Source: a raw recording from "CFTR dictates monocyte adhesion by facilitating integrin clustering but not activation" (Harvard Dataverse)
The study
The authors ask how CFTR, the channel mutated in cystic fibrosis, affects monocyte adhesion and the integrins involved. The flow-chamber collection compares monocytes with or without the chemokine CCL2 and with 0, 10 or 50 uM CFTR inhibitor, on three experiment days.

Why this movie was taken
It is one field of many, from the CCL2, no-inhibitor condition (14 September 2022). 'Adherence' names the assay, not each cell's behaviour. Cell source is not recorded here (other folders use human blood monocytes). The paper describes a chamber coated with P-selectin and ICAM-1. Greyscale is transmitted light with DIC-like relief; nothing is labelled, so integrins cannot be seen. Dark bands at top and bottom appear to be channel walls. Flow runs right to left (inferred). Single panel, 512 x 512 px, about 0.97 um per pixel (inferred); 30 raw frames, 0.1 s apart (inferred), 0 to 2.9 s, without registration or shading correction. No addition during filming is recorded; shear stress and time since flow began are unknown. Cell density differs between fields.

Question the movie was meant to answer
With CCL2 and no CFTR inhibitor, how do monocytes in this field behave under flow over about 3 s, and do they differ from one another?

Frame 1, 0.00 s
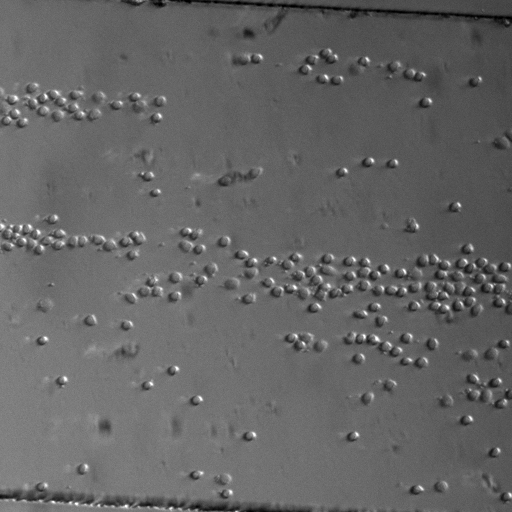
Monocytes are sitting on or near a floor that mimics inflamed endothelium, in a flow chamber coated with P-selectin and ICAM-1. In work on other leukocytes, PSGL-1 on the cell forms brief bonds with P-selectin. These bonds break at the rear as new ones form ahead, so the cell tethers and rolls. CCL2, acting through CCR2, can then switch β2 integrins such as LFA-1 to a high-affinity state that grips ICAM-1 and stops the cell. This field has CCL2 and CFTR left uninhibited, so it probes how monocytes behave when both are available; integrin state itself is unseen.

The population is already unevenly distributed. Many monocytes crowd into bands along the flow axis, while others sit alone on open substrate. Such strings can arise when attached leukocytes capture passing ones through selectin–PSGL-1 contacts, but patchy coating or uneven delivery of cells could also produce them. Most cells are compact and round, with strong relief, as expected of rolling or recently arrested cells. A few look broader and fainter, perhaps because they have begun to flatten, or lie slightly out of focus. A single frame cannot separate rolling from firm arrest; displacement over the next seconds will.

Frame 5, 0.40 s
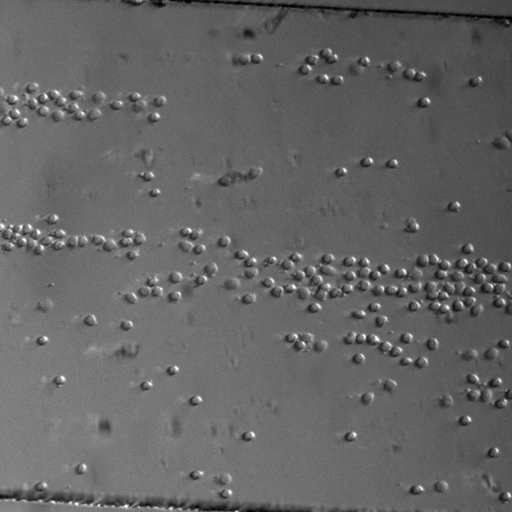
The monocytes now divide by behaviour: some creep downstream while most hold their place. Several compact, round cells on open substrate have moved about 1–2 µm with the flow in 0.4 s, roughly 2–6 µm/s. An unattached cell shows how slow that is: at 0.3–0.4 s it crosses the upper channel as a faint streak, covering more than 200 µm in 0.1 s without sticking. The creeping cells are therefore probably rolling on brief PSGL-1–P-selectin bonds, although rotation is not resolved. The fixed marks on the floor rule out stage drift.

Most monocytes within the strings, and the broader, fainter ones, show no clear displacement, consistent with firm arrest through β2 integrin–ICAM-1 binding; very slow rolling remains possible over so short a time. The strings are not wholly static: just downstream of a gap in the central band, one cell advances about half a diameter past stationary neighbours, the fastest movement among attached cells here. It may have fewer bonds, or be rolling partly over adjacent cells. All had the same CCL2 condition, so this difference probably reflects contact time, receptor number or integrin activation.

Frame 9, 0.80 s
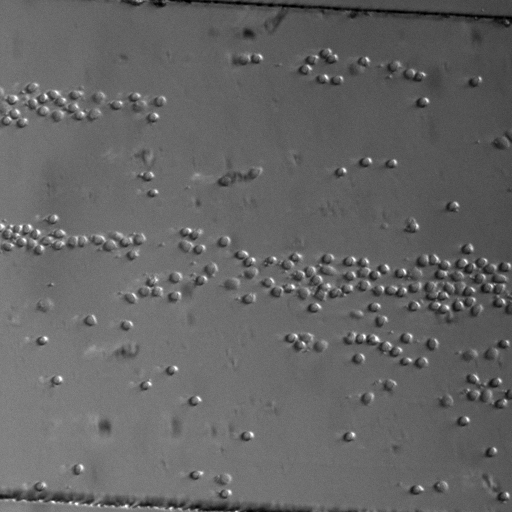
Rolling continues on open substrate, but two cells near the central band now show adhesion giving way. The mobile cell noted at 0.40 s creeps about 5 µm up to 0.7 s, then advances about 6 µm, half a diameter, within about 0.1 s, past stationary neighbours. Such uneven travel fits a few load-bearing bonds breaking, followed by recapture, though recapture is not yet shown. Its fainter outline at 0.8 s is probably blur from moving during the exposure, so it need not be riding over other cells.

A cell just below the central band lets go. It creeps about 4 µm in sharp relief from 0.00 to 0.7 s, then at 0.8 s it appears half-faded with a streak extending some 60 µm downstream, as expected if its last bonds failed during that exposure. Its earlier creep suggests that it had never arrested firmly.

Solitary compact cells advance more gradually, mostly about 1–3 µm over the interval (roughly 3–8 µm/s), with the faster ones toward the downstream part of the lower channel. This supports selectin-mediated rolling. Most banded and broad cells hold position again, strengthening the case for firm arrest without proving β2 integrin engagement.

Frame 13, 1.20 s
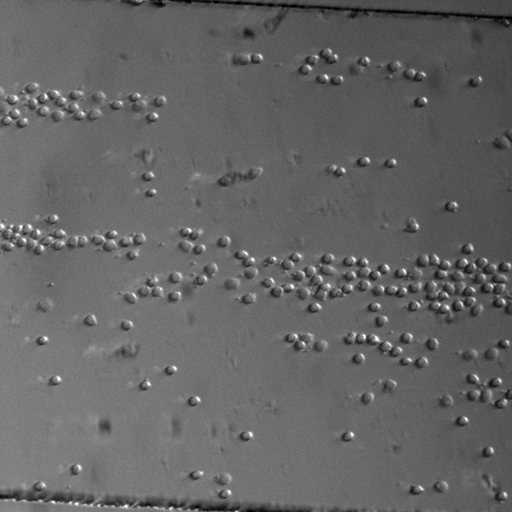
Monocytes are now both leaving and joining the adherent population. The cell released below the central band at 0.80 s is in free flow at 0.90 s, where it appears as a streak running downstream from where it had been held, at more than 2 mm/s. It is therefore detachment, with no recapture in this field.

Conversely, at 1.10 s a free cell enters from upstream as a streak at least 1.5 mm/s fast, heading straight for a solitary monocyte. By 1.20 s it is stopped, faintly, against that cell's downstream side. The struck monocyte shifts about 0.6 µm in the same 0.1 s, several times its previous step, so the two very probably touched. This is what secondary capture should look like; in monocytes and other leukocytes it uses L-selectin–PSGL-1 bonds between cells (PMC6527602). Direct P-selectin tethering after a collision is still possible.

The stop-and-go cell in the central band advances only about 4 µm, mostly before 1.0 s, and regains its compact relief, which supports recapture.

Solitary cells keep rolling at about 2–8 µm/s, yet a few barely move, so isolation alone does not predict rolling. Most banded cells still hold firm.

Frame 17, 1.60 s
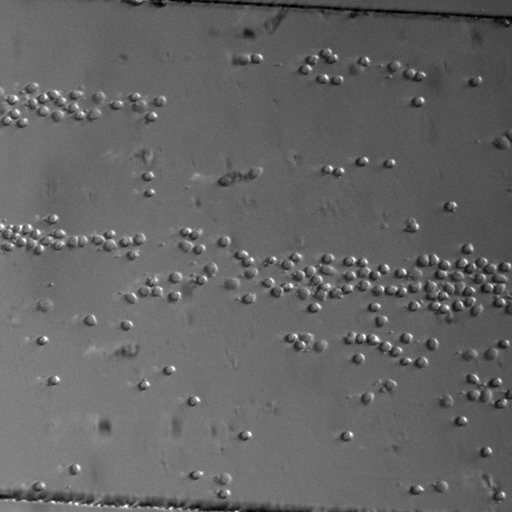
The newly arrived monocyte has been captured rather than merely passing by. It sharpens from a faint outline partly overlapping its neighbour to a compact, high-relief cell by 1.30 s; the first faintness is probably blur from a cell still coming to rest. It then creeps downstream, covering about 4 µm in 0.4 s. This fits secondary capture followed by transfer to P-selectin-supported rolling, although direct tethering to the floor remains possible. The neighbour also creeps faster than before the collision, about 1.5 µm in 0.4 s against roughly 0.4 µm, so the impact may have broken some of its bonds. There is no sign yet of a chemokine-triggered stop.

The stop-and-go cell in the central band, if followed correctly, now advances only about 2 µm, further supporting recapture. Other solitary cells still roll at about 2–7 µm/s, while several stay put. Two cells about 18 µm apart, in nearly the same flow, differ: one creeps and the other holds. Local shear is therefore an unlikely explanation; bond number, integrin activation or patchy coating are better candidates. Most banded cells remain fixed, with no clear new detachment, and another free cell crosses the lower half at 1.3–1.5 s without sticking.

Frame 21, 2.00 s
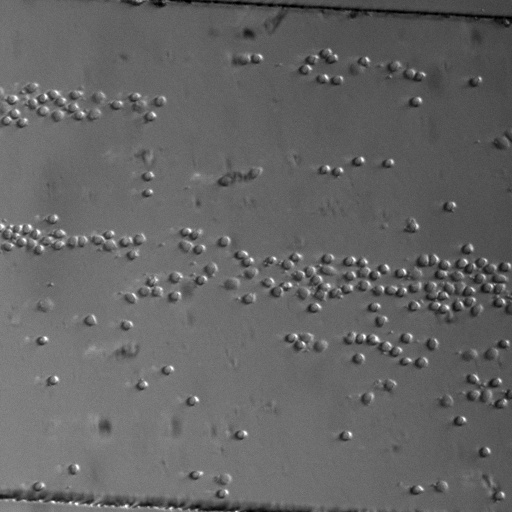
Rolling continues without a visible capture, detachment or lasting stop, and one solitary monocyte now shows directly that it rolls. A small speck on its surface has passed from the upstream to the downstream side of the cell's midline since 0.00 s, shifting about 5 µm over the cell while the cell itself advanced about 5 µm. A sliding cell would carry the speck unchanged, so this cell is turning as it travels.

The newly captured cell travels another 3 µm or so while its neighbour moves only about 1 µm, so a gap opens between them. This supports transfer to the floor, probably onto P-selectin, because a cell still held by its neighbour should not pull away so gradually.

Most moving cells cover about 1–3 µm in 0.4 s, but two solitary ones cover about 4 µm. One, in the lower channel, does so in a burst: after creeping steadily at about 3 µm/s it moves 3.6 µm between 1.6 and 1.9 s, peaking near 19 µm/s, then slows again. This suggests that a few load-bearing bonds failed before new ones caught it. A cell upstream at a similar distance from the wall moves only about 1 µm, again arguing against shear as the main cause. The other fast cell lies above the central band and moves more evenly, so the downstream bias in speed noted at 0.80 s does not hold generally.

Most banded cells remain fixed, consistent with arrest, while a few at the edges creep.

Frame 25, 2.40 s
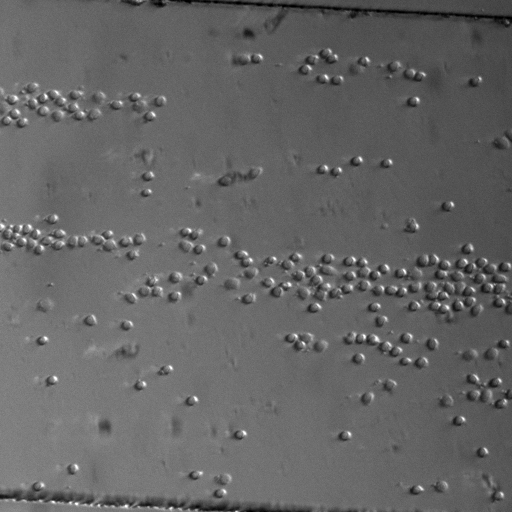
Selectin-type rolling persists at a slow, fairly even pace, with no clear capture, detachment or abrupt jump among attached cells. Two free cells streak past at 2.1–2.3 s, one in the upper channel and one near the lower wall, without sticking. Most moving solitary monocytes cover about 1–2 µm in 0.4 s (roughly 3–6 µm/s). The fast cell above the central band now moves only about 2 µm, yet keeps advancing. It therefore slowed without arresting, as expected if the small number of load-bearing PSGL-1–P-selectin bonds fluctuates; a stop through activated β2 integrin should instead hold it in place.

One solitary cell in the lower half develops a small bump at its downstream edge at 2.2–2.3 s as it creeps. A surface feature carried round by rotation could do this, but a trapped particle or small protrusion is equally possible.

The pair 18 µm apart still differs, one creeping about 1 µm and the other holding, so that contrast is sustained rather than a momentary pause. Most banded cells and the upper cluster remain fixed, again consistent with firm arrest.

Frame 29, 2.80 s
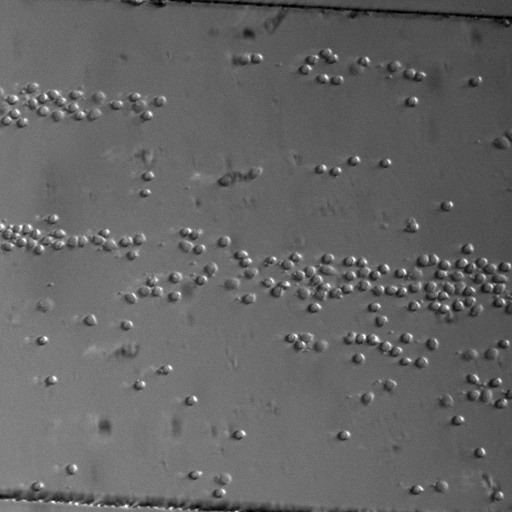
The monocytes remain split between slow rolling and holding, with no clear capture, loss or arrest. Most moving solitary cells advance about 1–2 µm in 0.4 s. The captured cell covers about 1.5 µm while its former neighbour moves about half as far, so it still rolls independently about 1.6 s after arriving, without a visible chemokine-triggered stop. The pair 18 µm apart keeps its contrast.

The clusters also contain mobile members: one monocyte at the upstream end of the upper cluster and another, the earlier stop-and-go cell, in the central band each advance about 3 µm past fixed neighbours. Crowding therefore does not guarantee arrest, and the upper cluster is not wholly fixed.

Such low speeds could reflect many PSGL-1–P-selectin bonds, or partially activated LFA-1 braking on ICAM-1, as in neutrophil slow rolling (PMC9692129). Cells that hold for nearly 3 s probably arrested before filming. Any contribution from CFTR needs the inhibitor fields.

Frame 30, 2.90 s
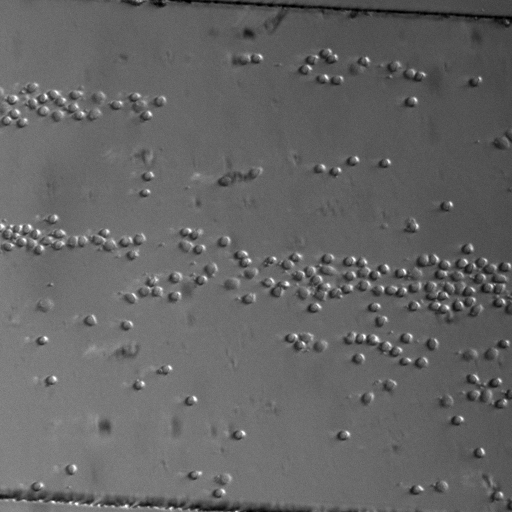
Slow rolling and holding continue side by side, with no clear detachment, jump or new arrest. Only 0.1 s has passed: the solitary monocytes above the central band shift by at most about 0.5–1 µm downstream, too little to judge individual speeds but in keeping with their earlier creep. Their neighbours in the band stay fixed. A partial outline appears at the upstream edge beside the lower wall, probably a monocyte entering the field. Its edge is not drawn out into the long streak that free cells leave, so it has probably already slowed at the floor; one frame cannot show whether it will roll or stop.

Over about 3 s, then, monocytes given the same CCL2 exposure behave differently: many hold, consistent with β2 integrin–ICAM-1 arrest, while others roll slowly, probably on P-selectin. One detached and one was captured, but no roller clearly converted to a lasting stop. Uneven integrin activation, bond number or coating could explain this. The strings hold most of the fixed cells, which fits arrest building up before filming.

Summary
Monocytes in this field either hold or roll slowly on a P-selectin and ICAM-1 floor. In other leukocytes, PSGL-1–P-selectin bonds support rolling, and chemokine-activated β2 integrins then grip ICAM-1. Here the bonds and integrin state are unseen.

From 0.00 s many cells already lie in strings along the flow, and most of these hold to 2.90 s, probably having arrested earlier. Some two dozen cells, mostly solitary and compact, creep downstream; three cover about 15 µm by 2.90 s (near 5 µm/s), and a speck carried over the surface of another shows that it truly rolls. One cell in the central band steps about half a diameter at 0.7–0.8 s, slows by 1.20 s, and ends about 27 µm downstream. A cell below that band creeps, lets go at 0.80 s and is swept off at more than 2 mm/s. Another flies in at 1.10 s, strikes a solitary monocyte, is held by 1.20 s and rolls on alone to 2.90 s. At least seven other free cells cross without sticking.

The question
Under CCL2 without inhibitor, monocytes in this field clearly differ: most hold, a minority roll at a few µm/s, one moves by stop-and-go, one detaches and one is captured. Comparing 0.00 with 2.90 s shows holding versus creeping best. The neighbouring pair 18 µm apart makes the difference hardest to blame on flow: one covers about 10 µm while the other moves barely 1 µm. Frames from 0.70 to 1.30 s show the step, loss and capture.

The movie answers the behavioural question clearly for this field, but the mechanism only partly. Three seconds cannot separate firm arrest from very slow rolling. Alone, it says nothing about what CCL2 or CFTR contributes. Companion fields from the same day help with CCL2: about 90% or more of tracked cells move under 3 µm in 2.9 s in this and two other CCL2 fields, but only about 5% do in two fields without it. That fits CCL2 promoting the holding state, although fields are few and shear and time under flow are not recorded.

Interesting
1. A solitary monocyte in the lower downstream part of the channel slows progressively: about 5 µm in the first 0.8 s, then 3, then under 2, and about 0.5 µm in the last 0.5 s. It may be gaining bonds or engaging integrin, making it the best candidate for an approaching stop. The slowing is fairly certain; the cause is not. Longer tracking with β2-blocking antibody or a CCR2 antagonist would test it.

2. The broad, low-relief solitary cells hold throughout, whereas the rollers are compact, although many compact cells hold too. Flattening may strengthen or follow arrest. I am moderately sure of the association, but focus could mimic flattening. Interference reflection imaging of contact area during flow would test it.

3. The captured cell flies straight at an attached neighbour, nudges it, then pulls away onto the floor. This could be how strings grow; in monocytes, L-selectin–PSGL-1 contacts support such secondary tethering (PMC6527602). The contact is fairly certain, but one event may be coincidence, so confidence in the link to strings is low. Compare capture positions with chance, with and without L-selectin blockade.

